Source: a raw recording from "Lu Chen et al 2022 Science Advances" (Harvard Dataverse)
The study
Six awake head-fixed mice were filmed with a miniscope and a behaviour camera during air, heat or von Frey stimuli to the face, with whiskers intact or trimmed; other sessions used fibre photometry. The authors' code scores stimuli, whisking and wiping.

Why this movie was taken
It is one session of that set, not chosen for its content: C57 mouse c2h1 on a wheel, whiskers trimmed off, noxious radiant heat (halogen lamp, 4-5 s) to the whisker pad every 20-30 s. Synapsin-GCaMP6f reports calcium in layer 2/3 of barrel cortex, around the C2 barrel. Left: smoothed local dF/F, broad background changes subtracted (black = each pixel's 30th percentile, white = +7.2%); vessel outlines can come from motion or blood volume. Top right: raw fluorescence, half size. Bottom right: mouse camera, log contrast, nearly dark with the lamp off; whisk cycles not resolved. The excerpt is 160 frames of 0.2 s (each a mean of 4), 117.5-149.5 s of a 35-min recording. Lamp on, from camera brightness: frames 21-46 and 121-147. Brain panels are rigidly motion-corrected. Camera sync is approximate, so sub-second lags are unreliable. Pixel size unknown.

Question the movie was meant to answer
Does calcium activity in this field change around heat stimuli or the mouse's movements, and if so where and when?

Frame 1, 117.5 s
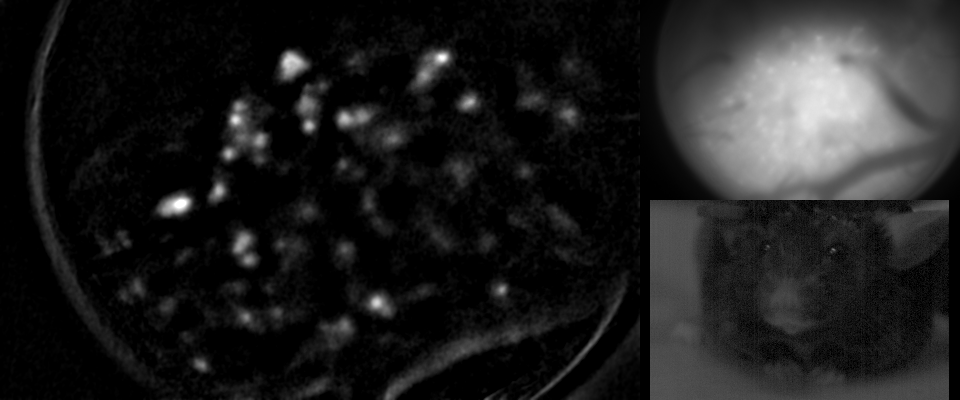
Layer 2/3 neurons of barrel cortex are active here before any heat arrives in this excerpt. The synapsin promoter drives GCaMP6f in both excitatory and inhibitory neurons, so a brightening spot reports calcium entering during spiking, probably in one soma or a few overlapping ones plus nearby neuropil.

In other work, whisker-follicle afferents reach this cortex through the trigeminal brainstem and thalamus, and layer 2/3 combines that drive with motor and arousal signals. Noxious skin heat excites trigeminal nociceptors, which also have routes to somatosensory cortex. Trimming removes most whisker contact but spares the follicles and their muscles, so whisking can still generate feedback. The lamp will test whether heat, the movements it provokes, or both change this activity.

With the lamp off, the mouse faces the camera with its forepaws low and no paw at its face; one frame cannot show whether it is whisking or running. Dozens of scattered spots stand above their own low baselines, strongest in several clusters, while much of the field stays near baseline. Activity is therefore sparse and uneven, and it may be spontaneous, movement-related or left over from an earlier stimulus. The bands along the large vessel and window rim probably reflect motion or blood volume rather than spiking.

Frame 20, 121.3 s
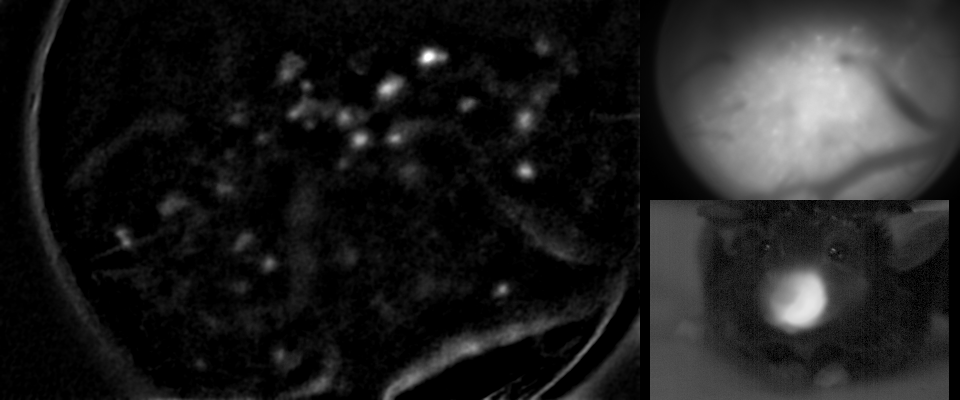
Layer 2/3 activity reorganised before the heat arrived, so this change cannot be credited to nociceptors driven by the coming stimulus. Over about three seconds, the group of neurons that had been strongest on the left dimmed, and much of the lower field became quieter. A neighbouring cluster in the upper middle brightened around 119.5-120.1 s, then partly faded as other nearby spots rose. GCaMP6f signals from brief firing usually decay within a second, so spots that persist probably reflect repeated spiking, while the turnover suggests different small ensembles taking over.

The mouse shifted a forepaw at 118.5-118.9 s. The raw fluorescence rose by about 5% across the whole field at the same moment, then sank by roughly 9% to its lowest level as the paws stayed still. Arousal or movement signals reaching neuropil could do this, and so could refocusing or blood-volume change, since tissue and vessels brightened alike. The new cluster followed this shift by about a second, so movement may have contributed to the reshuffling, but spontaneous turnover is equally possible.

The lamp now lights the snout. Skin must warm before heat nociceptors fire strongly, so this frame mostly captures the pre-heat state. No wipe is visible yet.

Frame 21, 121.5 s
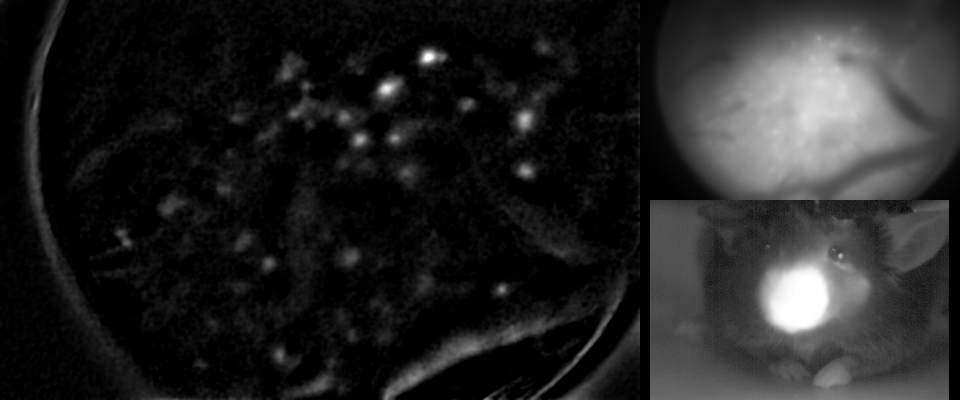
Layer 2/3 has not visibly responded in the first fraction of a second of heating. The same neurons in the upper and right-hand clusters that were active before the lamp came on are still the strongest. The slight dimming of one group and faint rise of a spot lower in the field are no larger than ongoing flicker, and the raw fluorescence is flat.

The lamp is still brightening on the whisker pad and snout, so radiant energy is entering the skin at a rising rate. The delay is expected: in rats, trigeminal heat nociceptors began to fire when the skin surface reached about 46 °C on average (PMC2910000), and warming probably takes far longer than conduction to cortex. Light alone has evoked no obvious startle-like burst here either.

The mouse keeps the visible eye open and both forepaws low beneath its chin, so it has not begun wiping. More of its face and paws shows because they are better lit.

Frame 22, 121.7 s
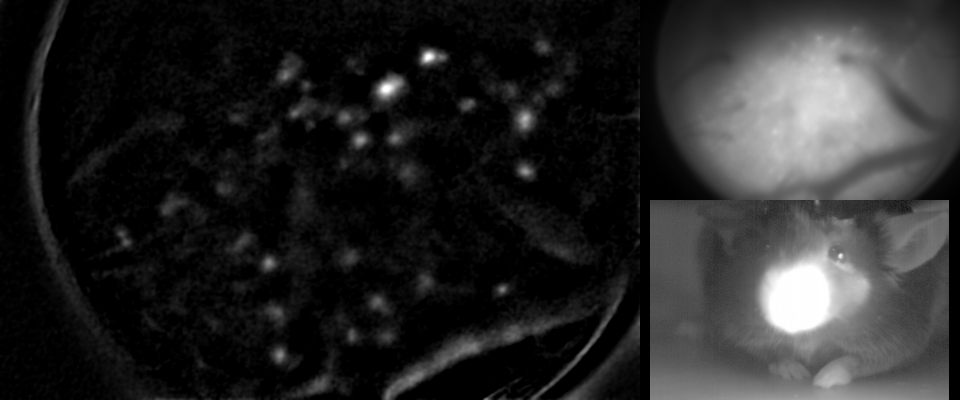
A few layer 2/3 neurons in the lower field have begun to brighten together, while the upper cluster that led before the lamp stays strongest. Four or five faint spots now stand out where there was little signal at 121.5 s, and one upper spot has strengthened slightly. GCaMP6f rises within a couple of hundred milliseconds of spiking, so this could be a small ensemble starting to fire. With only one frame, it could equally be more of the turnover seen before the heat.

If it holds, skin heating is only one candidate. Early warmth-sensitive afferents, the sudden light, arousal or unresolved whisking could also drive it, and nociceptor firing is probably still limited this early. The mouse keeps its eye open and its forepaws in place, so no wipe accompanies the change.

The whole face is better lit than at 121.5 s, so heating power is still climbing.

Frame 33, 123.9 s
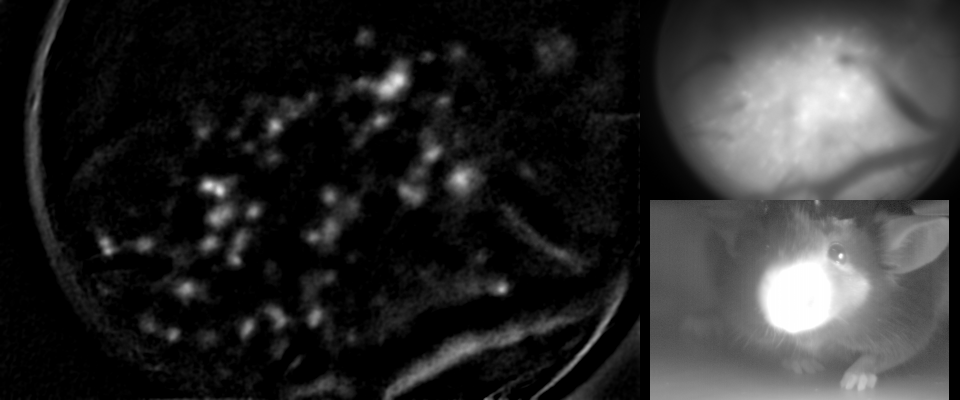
Layer 2/3 has moved from activity led by one upper cluster to a wide, patchy ensemble, about 2.5 s into heating. That cluster strengthened around 122.1-122.7 s, then weakened and changed shape, probably as neighbouring neurons took over. From about 123.3 s many spots rose, and by 123.9 s groups on the left, centre and centre-right are active together: strong spots went from about 3 to 13 of 141 followed. The right-hand pair faded, and several of the faint lower spots seen at 121.7 s did not persist, so that group was probably turnover.

A broader change came first. The raw fluorescence of the whole field climbed from 121.9 s, by about 5% by 122.9 s and 8% by 123.9 s, and its first part preceded any visible paw movement. Tissue and vessels brighten alike, so scattered neuropil calcium, refocusing or blood-volume change could all contribute, but the centre and left rise most.

The mouse lifted a forepaw at 123.1-123.3 s and planted it farther out by 123.5 s, just as the sharp spots rose. In other work, about a third of layer 2/3 barrel-cortex neurons increase activity when a mouse starts running, far more than with whisking alone (PMC6565743). Heat-driven input, early warmth, movement or arousal could each explain the recruitment, and the approximate sync cannot order the paw and the spots. The paw stays low: this is repositioning, not a wipe.

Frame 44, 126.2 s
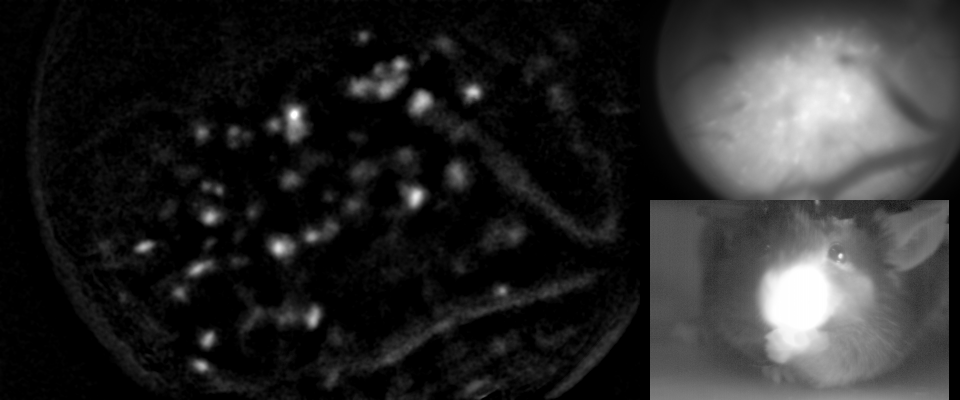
Layer 2/3 neurons reach their strongest activation of the excerpt so far while the mouse holds still in the heat, just before it wipes. Strong spots grow from 13 to about 20 of 141 by 124.9 s, and the share of the field above about +3.4% doubles from 1.0% to 2.2% by 125.3 s. One cell or small group left of the upper cluster and another to its right brighten, the upper cluster resolves into several spots, and groups on the left and centre-right join them. They last for a second or more, suggesting sustained spiking. The paws are planted from 123.5 s, so a reach for the face cannot have started this activity, but heat input, arousal, whisking, the preceding paw shift or movement preparation could have.

The mouse then begins a probable nocifensive wipe, more than 4 s into heating. One forepaw is blurred over the lit cheek at 125.6 s, both are up by 125.8-126.0 s and they meet at the lower snout by 126.2 s. That delay fits nociceptors recruiting brainstem and motor circuits as skin warms.

The bright ensemble shrinks by about half as the paws lift. The vessel outlines and window rim, raised since 123.3 s, also drop abruptly at 125.8 s, so brain motion or refocusing may explain part of both the gain and the loss.

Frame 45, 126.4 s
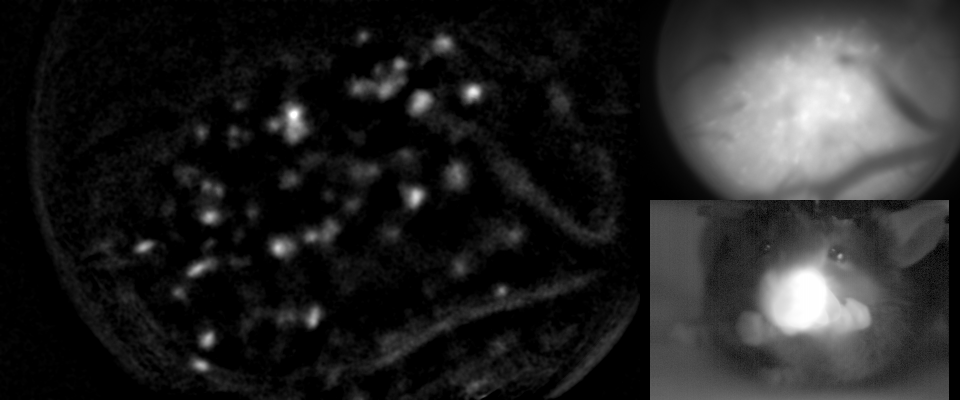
The mouse is now wiping: within about 0.2 s its forepaws have gone from together beneath the snout to spread on either side of it, with overlapping paw outlines showing fast movement within this averaged frame. This supports the earlier reading of the lift as the start of a nocifensive wipe, although grooming uses similar bilateral strokes. The face and surroundings also dim, so the lamp is probably shutting off. Warmed skin cools more slowly than light fades, so nociceptors may keep firing, while the paws now add touch to the follicles and snout.

Layer 2/3 neurons show no matching surge. Most of the spots established before the lift keep their positions and strength; one at the upper edge brightens and a lower-right group fades, within ordinary turnover so far. The stroke therefore has not recruited a broad new ensemble yet, but GCaMP6f rise time and approximate sync mean that a response could still emerge.

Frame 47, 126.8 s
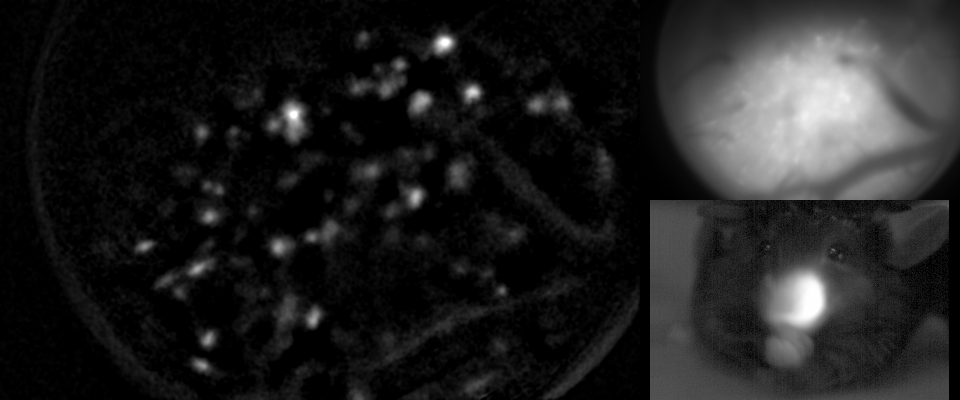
The mouse has finished the visible outward part of its wipe and brought both forepaws back together: they are just below the snout by 126.6 s and lower, under the chin, by 126.8 s. That quick return fits one cycle of a brainstem-patterned bilateral stroke, and the paws could either stop here or start another. The face keeps darkening as the lamp dies down, so heating is falling, though warm skin may still drive nociceptors.

Layer 2/3 neurons show a small, local change. The upper-edge cell or group keeps strengthening across all three moments, which makes renewed spiking there more likely than flicker. At 126.8 s a pair beyond the large vessel on the right brightens, as does an elongated spot at lower left. Paw touch on the follicles, residual heat or arousal could drive these, but the new spots need to persist. Most other neurons hold steady, so the wipe still brings no field-wide surge. The vessel bands swell at 126.6 s and then weaken, probably from brain motion during the stroke.

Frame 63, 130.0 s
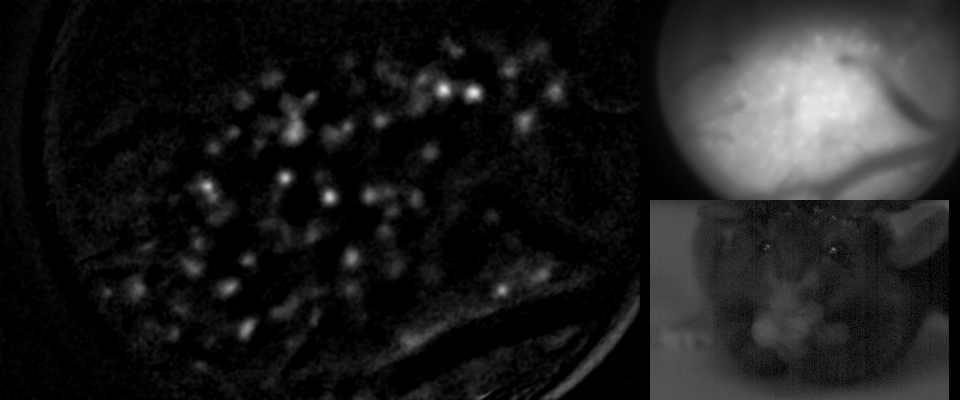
The mouse begins a second wipe or grooming bout about two seconds after the lamp shuts down. Its forepaws rest under the chin from 126.8 s to about 128.4 s. One then swings out beside the snout at 128.6 s, drops low at 128.8-129.0 s and strokes again from 129.2 s, and both paws gather at the lower snout by 130.0 s. The lamp glow is nearly gone by 128.4 s, so direct heating can no longer drive these strokes; residual nociceptor activity in warm skin could, but so could ordinary grooming.

Layer 2/3 neurons become more active in the pause between the two bouts. About a second after the first wipe ends, a central cell or small group flares at 127.4-127.8 s, a cluster left of the upper field strengthens, and the bright share of the field nearly doubles before declining over about two seconds. Two spots left of centre, and later a pair at upper right, rise by 128.4-129.0 s and persist, which suggests repeated spiking. The right-hand pair seen at 126.8 s fades, so it was probably turnover.

The raw fluorescence also rises across the field by about 3-5% at 128.6-129.4 s as the paw starts moving, then falls while most of the strongest groups dim by 130.0 s. That could be a movement or arousal signal, or motion and blood volume, since the large vessels darken in the local signal from 127.8 s.

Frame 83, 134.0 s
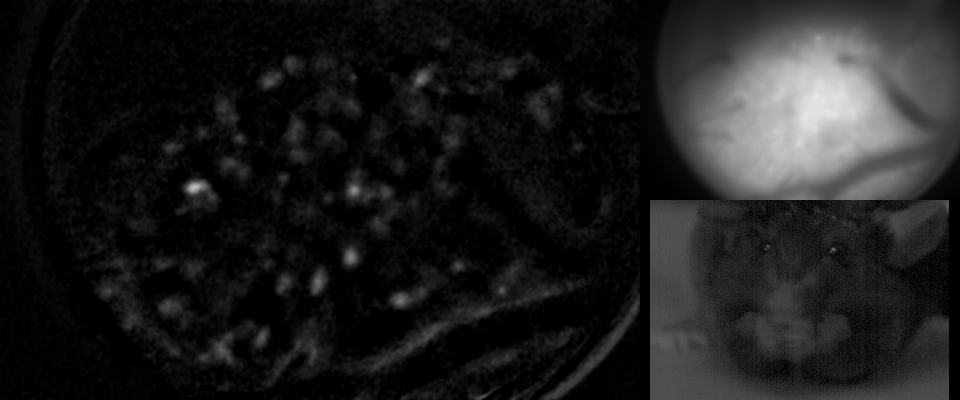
The mouse is in a sustained bout of face strokes, cycling faster than these averaged moments can follow. Its forepaws meet below the snout at 130.4-130.6 s, are on the face by 130.8 s, meet low again at 131.6 s and at 133.0-133.2 s, and are spread beside the snout at 134.0 s. They appear in two positions within single 0.2 s averages at 131.2, 131.8 and 133.4 s, so a stroke can take 0.2 s or less. That fits the nose strokes of mouse grooming, 5-10 in about a second (PMC552313). With the lamp off for seconds, grooming now looks at least as likely as a lingering nociceptive wipe.

Layer 2/3 neurons do not ramp up with this repeated touch; the bright share of the field sinks to well under half its level at the start of the bout. The upper-right pair gives way to an elongated neighbouring group by 131.4 s, when another spot flares at the upper edge; both then fade. The two spots left of centre decline steadily, while a left-hand cell or small group and a central one peak around 133.0-133.6 s. Such staggered peaks suggest turnover among small ensembles. By 134.0 s most spots are dimmer and more diffuse, through weaker firing or, since vessel bands also shift, brain motion or defocus.

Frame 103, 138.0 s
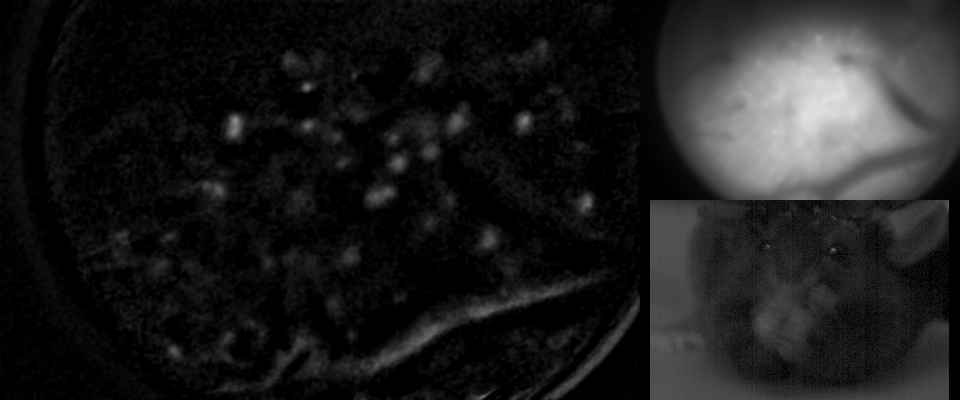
Layer 2/3 neurons become more active as the mouse pauses its strokes, as they did after the first wipe at 127.4-127.8 s. The forepaws are back together under the chin by 134.4 s and rest there until about 136.8 s. Two central groups brighten at 134.6 s but give way by 135.4 s, a second into the pause, to a tight central pair, an upper-edge group and another group at upper right; a left-hand one flares at 136.0 s. The bright share of the field climbs from 0.1% to 0.9%, against 1.2% in the earlier pause. Refocusing alone should not swap which cells lead, so firing probably changed. Possible causes are release from movement-related suppression, lingering touch feedback, an arousal shift or unseen whisking; neither direct heat nor ongoing paw strokes can account for it.

Several groups are already fading by 136.6 s, before the paws rise at 137.0 s and reach the lower snout at 137.2 s. At 138.0 s one paw is higher on the cheek while the other stays at the snout, much like the asymmetric strokes of mouse grooming (PMC552313). The raw fluorescence rises briefly across the field, by about 4%, as these strokes begin, then falls below its earlier level. The stronger vessel bands suggest that brain motion or blood volume adds to the later dimming.

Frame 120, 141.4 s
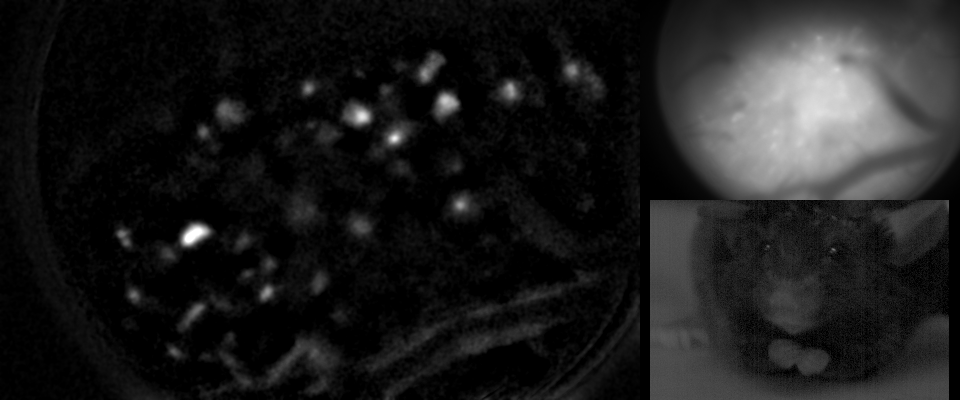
Layer 2/3 neurons rise strongly again after the mouse stops stroking, with the lamp off for more than ten seconds, so current heating cannot be the cause. A few spots along the lower-left margin rise at 138.6 s while the paws are still stroking the face. The paws are back under the chin by 139.2 s; more groups appear by 139.6 s, and lower-left and upper-central ensembles are strong together by 140.2-140.6 s. At its peak about 1.2% of the field is bright, as in the pause at 127.6 s but only about half of the maximum reached during heating at 125.3 s.

This is the third pause in face strokes to be followed by a rise about a second later, which strengthens a link to stroke offset. Different cells take part: only one of the spots active here was also active in the pause at 135.4 s. Released movement-related suppression, delayed touch feedback, an arousal change or unresolved whisking are possible causes.

Peaks are staggered: one central spot fades as its neighbour rises, and many lower-left spots weaken by 141.4 s while one left-hand group stays intense. That favours real firing, although shifted vessel outlines and crisper raw spots suggest that refocusing adds contrast.

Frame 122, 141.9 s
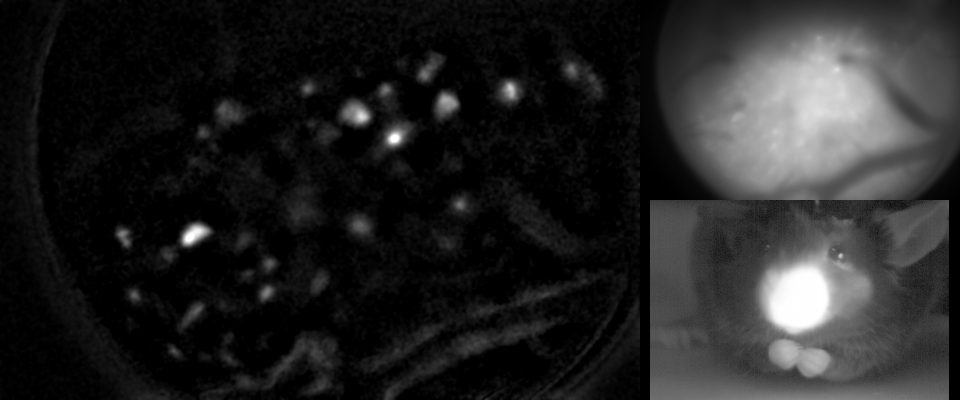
Layer 2/3 neurons enter the second heat trial with the ensemble that built up after the last strokes still active, and lamp onset brings no broad response in its first fraction of a second. The intense left-hand group and the upper-central and upper-right groups keep their positions, while several lower-left spots and one right of centre go on fading, as expected if calcium from the earlier burst is clearing.

The exception is a central cell or small group that strengthens at both 141.7 and 141.9 s, with a fainter neighbour just above it rising by 141.9 s. Renewed spiking is likely there, but skin has probably had too little time to warm for nociceptors to be the cause. Ongoing turnover, the sudden light or arousal are better candidates.

The lamp beam now strikes the snout and whisker pad, and the mouse holds its forepaws still beneath its chin with the lit eye open. The starting point resembles the first trial more than the bright left-hand group suggests: about 5-7 spots are strong at each lamp onset and the raw fluorescence is almost the same, but different cells lead and several are still decaying.

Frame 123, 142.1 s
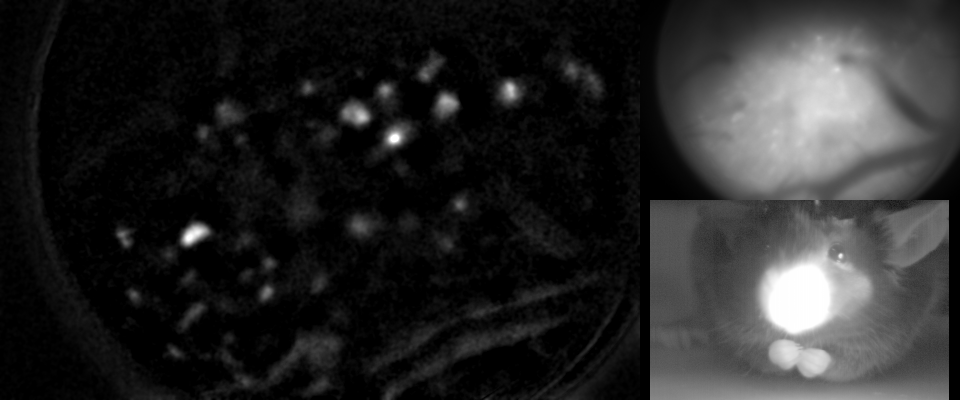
Layer 2/3 neurons still show no broad response to the second heat trial. The left-hand, upper-central and upper-right groups hold nearly the same strength as at 141.9 s. The central cell or small group that rose around lamp onset has stopped climbing and is, if anything, slightly weaker, so it probably fired a brief burst rather than starting a growing heat response. Its fainter neighbour just above stays up, while several lower-left spots keep dimming slowly, consistent with calcium clearing after the earlier activation. Small rises elsewhere are within flicker.

The lamp's output is still climbing, with more of the face, ear and paws lit, so the whisker pad is absorbing heat but has probably not warmed enough to drive nociceptors strongly. The mouse keeps its forepaws together under its chin and its eye open, so neither the growing light nor the early warming has triggered a visible startle, lid closure or wipe.

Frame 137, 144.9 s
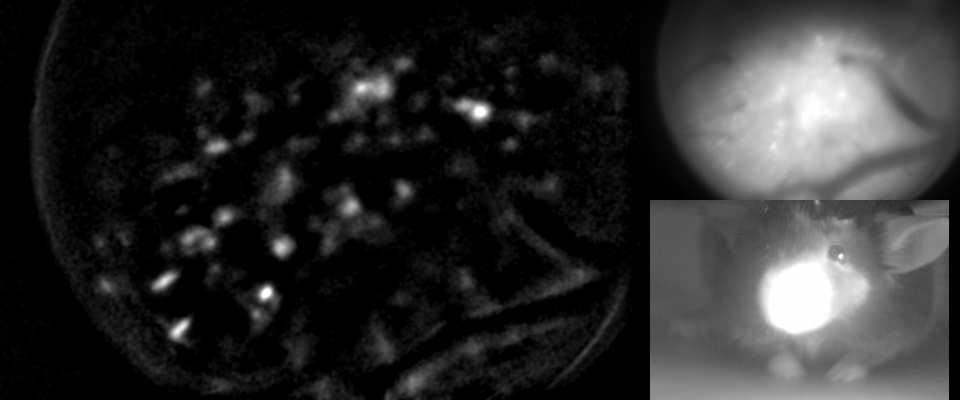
Layer 2/3 neurons recruit a wider ensemble during this heat trial, and they start while the forepaws are still. From about 142.3 to 143.1 s, roughly a second after lamp onset, groups rise along the left, centre and upper right, while the central spot from lamp onset fades steadily. The raw fluorescence of the field climbs by about 4% at the same time, close to the early rise in the first trial. Paw movement therefore did not start this wave, although early warmth input, light, arousal, unseen whisking or ongoing turnover could have. Shifted vessel edges leave some room for brain motion.

Many groups have weakened by 143.9 s. The mouse then begins to move its paws at 144.1 s and plants them apart on the wheel by 144.7-144.9 s, probably bracing or stepping rather than wiping. With this movement comes the largest field-wide brightening of the excerpt so far: the raw fluorescence rises about 12% above its lamp-onset level. Vessels brighten in proportion, so neuropil calcium and refocusing or other optical change are mixed, but an upper-right group intensifies and an upper-central cluster flares above the general rise at 144.9 s.

The first trial also paired forepaw repositioning at 123.3 s with field-wide brightening and new spots, which strengthens a link to movement or arousal. Both occur seconds into heating, so nociceptor input could be driving the cortex, the movement or both.

